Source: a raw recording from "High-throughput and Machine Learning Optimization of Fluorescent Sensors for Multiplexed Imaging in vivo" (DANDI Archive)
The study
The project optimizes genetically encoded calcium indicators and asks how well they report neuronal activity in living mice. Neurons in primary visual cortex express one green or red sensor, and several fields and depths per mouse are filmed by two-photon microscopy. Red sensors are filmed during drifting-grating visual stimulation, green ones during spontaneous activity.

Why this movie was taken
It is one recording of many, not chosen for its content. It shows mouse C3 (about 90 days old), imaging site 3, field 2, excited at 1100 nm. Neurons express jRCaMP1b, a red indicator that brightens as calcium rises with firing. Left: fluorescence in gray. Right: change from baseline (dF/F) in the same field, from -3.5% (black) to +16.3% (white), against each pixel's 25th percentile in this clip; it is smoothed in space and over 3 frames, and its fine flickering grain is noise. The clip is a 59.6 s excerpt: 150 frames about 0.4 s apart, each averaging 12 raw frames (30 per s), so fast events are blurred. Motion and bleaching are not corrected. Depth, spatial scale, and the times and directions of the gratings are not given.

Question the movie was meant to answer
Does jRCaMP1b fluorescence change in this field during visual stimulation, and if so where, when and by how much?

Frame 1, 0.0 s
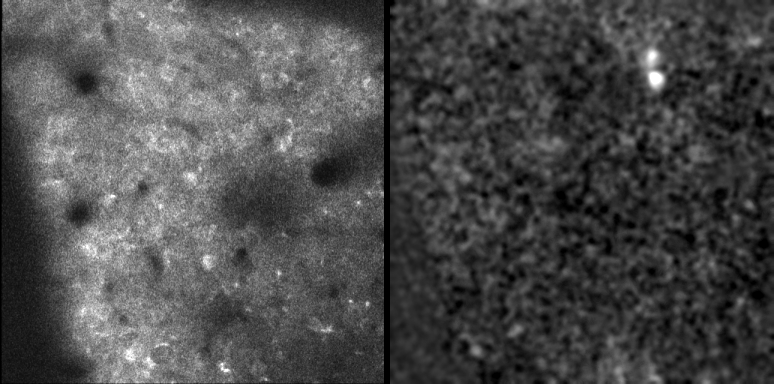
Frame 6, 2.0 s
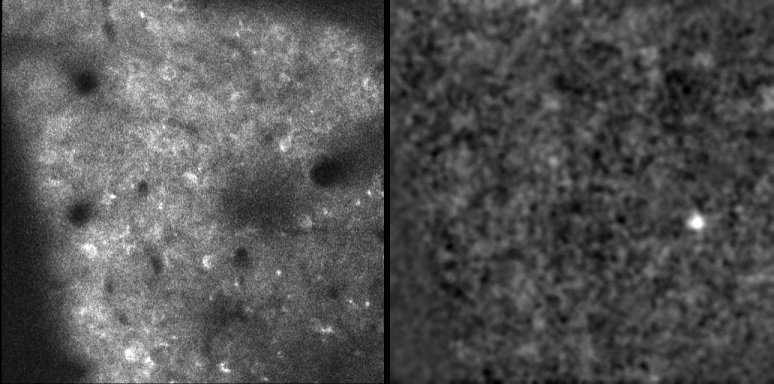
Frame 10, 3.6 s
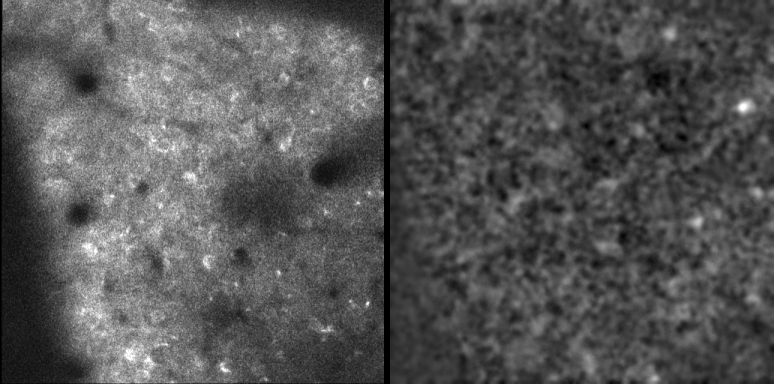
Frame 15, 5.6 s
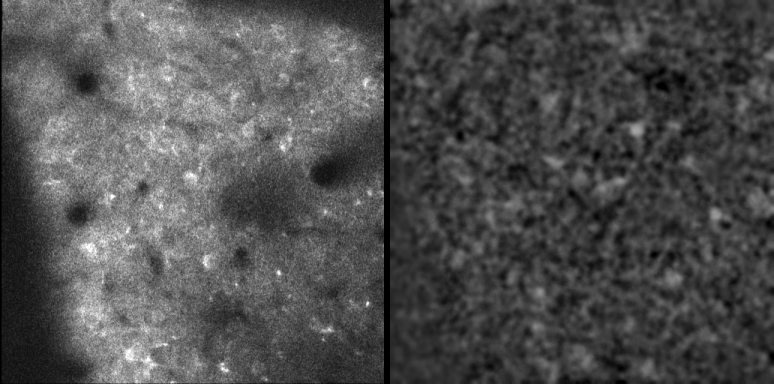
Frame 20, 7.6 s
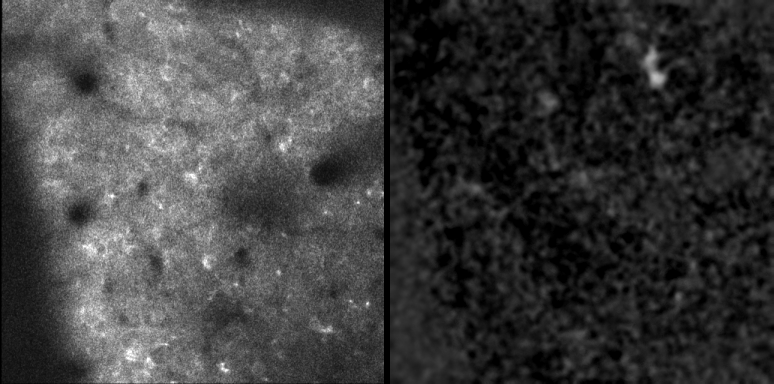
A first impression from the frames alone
The pair fires in the inferred blanks, and which member fires may depend on the grating just seen. Seen: activity falls between neuropil peaks near 0, 7, 15, 23, 31, 40, 48 and 55 s, so every inferred blank holds an event in at least one member. The kymograph shows both parts at about 0, 7, 31 and 40 s, the upper alone or nearly so at 15, 48 and 55 s, the lower alone at 22.8 s. Compared 32 s apart, three of four blanks match in type (0/31 both, 7/40 both, 15/48 mainly upper); 22.8/55 does not. Inference: a response to blank screen alone should not depend on the previous trial. A match every four trials would suggest an offset or after-response carrying the orientation of the grating just ended, a short trace of the past stimulus.

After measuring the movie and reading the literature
Two neighbouring visual neurons fire when gratings end
Two adjacent spots in a mouse's visual cortex, probably two neurons, stay quiet while moving stripes are shown and brighten about a second after they vanish; whether the response depends on which stripes were just seen cannot be settled with eight trials.

What could not be tested comes first: there is no stimulus log, so blank times are inferred, and only 8 of about 40 trials are in the excerpt, the first cut short. Orientation dependence therefore rests on 3-4 pairs of trials.

The two spots are real. The upper fires in 8 of 8 inferred blanks (once barely), the lower in 5 of 8, and neither in any of 8 inferred gratings. Peaks reach 37% against 2-2.5% noise. The event image shows two adjacent cell-like bodies, the upper with a thin process; that they are two neurons is inferred. Image shift is within 0.1 pixel. Frame averaging limits timing to 0.4 s but could not create such events.

Are these times blanks? Folded on absolute recording time, tissue brightness rises at the same phase of a 240-frame cycle in five of six movies, and dark-margin light steps with it. The published red-indicator protocol is 4 s blank then 4 s grating, eight directions, 40 trials; this recording lasts 321 s. The pair starts roughly 0.6-1 s after the inferred offset. This is an offset or blank response, not leftover grating signal. Similar strict blank-only spots occur in none of the three other jRCaMP1b movies but in both jRGECO1a movies, one with an unclear clock.

Does it carry the past stimulus? Grating-phase patterns recur more at four trials than at three or five in six of six movies, pooled p < 0.001, though below 0.05 singly in only two. Ordered 45-degree steps would give this. The pair's joint amplitudes match best at four trials (p = 0.0095). But corrected for choosing the lag p is 0.047, and 0.147 without the cut trial; five trials also matches; late windows give about 0.2. The claim that WHICH member fires depends on the grating is not supported (p = 0.095-0.53), and blank-preferring spots in general do not recur at four trials (pooled p = 0.62).

I commit to an offset or blank response (about 92%) whose size may depend on the preceding orientation (about 40%). Chance or arousal, and stripe phase at offset, remain open; mechanism and cell type are untested. A memory trace is not justified.

The nearest known result is stimulus information in cat V1 off-responses, including off-responses to gratings; mouse V1 shows an orientation-selective rebound after brief flashes, and some VIP cells are suppressed by gratings. What is left is a clear two-cell example: a new case of a known kind. The whole recording, with five repeats per direction, would settle it.

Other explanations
1. Offset response varying by chance or arousal, unrelated to orientation (about 40%). For: 3-4 pairs of trials, unstable p, lag 5 also matches; no behaviour recorded. Against: joint p near 0.01-0.04 at a lag marked by grating responses.
2. Local luminance or contrast step at offset: stripe phase left at the receptive field varies by direction, so an ordinary ON/OFF cell could vary by trial (about 20%, overlapping). Untested; needs the stimulus log. Against weakly: late onset, but 0.4-s bins and a slow indicator blur it.
3. Suppressed-by-contrast cells such as VIP interneurons, released at offset (about 25% as mechanism; compatible with tuning). For: no event in 8 gratings each. Against: the signal is an event already decaying late in the blank. Cell type untested.
4. Decay of grating-driven calcium (below 3%): no rise during gratings (0 of 8).
5. Motion, focus, light leak or haemodynamics (below 3%): shift within 0.1 px, change local and 10-37%, surrounding ring subtracted; tissue offset blip r = 0.13 with pair (7 trials). Against dismissal: weak correlations with focus (0.27) and image similarity (-0.34), small and expected partly from the events themselves.
6. One cell seen twice (about 10%): traces r = 0.77. Against: upper alone at 14.4 s, lower nearly alone at 22.4 s.
Processing: each frame averages 12 raw frames, so timing is only good to 0.4 s, but averaging and a per-pixel 25th-percentile baseline cannot create phase-locked local events; the right panel's smoothing was avoided by measuring the left. The excerpt matters more: it holds 8 of about 40 trials and cuts trial 14, and this could have produced the apparent 32-s match.

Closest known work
Nearest: PMC2785877 (opened in passages): anaesthetized cat area 17; off-responses carry stimulus identity, last hundreds of ms, and also follow sinusoidal gratings. Same: V1 activity after offset is informative about the stimulus just ended. Differs: spikes, letters, ensembles. Left as new: only an example of two adjacent mouse cells with delayed offset events; their orientation dependence is unproven.
PMC4537103 (opened in passages): mouse V1 late rebound after grating flashes, about 2 s, orientation selective; not evident in LFP for flashes over 200 ms, whereas gratings here probably last 4 s, and those cells also have early responses.
PMC7591255 (opened in passages): VIP cells suppressed by high-contrast gratings of all directions. Same: quiet in gratings. Differs: non-selective suppression; no offset tuning seen in the passages read.
PMC4846379 (opened in passages): supplies the likely design (4 s blank, 4 s grating, 8 directions, 40 trials); no offset responses as a finding in the passages read.
PMC8699744 (search abstract only): macaque V1 persisting activity as iconic memory.
PMC6098074 (opened in passages): calretinin interneurons; no stimulus-offset response found in the passages read.

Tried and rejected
Against the tuned reading: best-of-lags correction p = 0.047, and 0.147 without trial 14; lag 5 p = 0.024. Late windows p = 0.18-0.22; without trial 14 the joint p exceeds 0.05 in 5 of 8 windows. Upper-minus-lower not significant in any window. Blank-phase recurrence: 60 spots of this movie p = 0.23, its 10 blank-preferring spots p = 0.30, pooled over 6 movies p = 0.22 and 0.62. Single spots with lag-4 blank p < 0.1: 8 of 60, near 6 expected. Pixelwise analysis: grating-phase lag 4 was near zero in this movie (-0.05) though above lags 3 and 5, and blank-phase lag 4 did not stand out in 578, 577 or 590. Grating-phase recurrence per movie: p = 0.000, 0.004, 0.099, 0.145, 0.195, 0.073.
Other: motion and focus and tissue blip do not drive the pair. Period search peaked at 235 frames in this movie alone and 240 pooled, broad. Last literature search refused for quota.

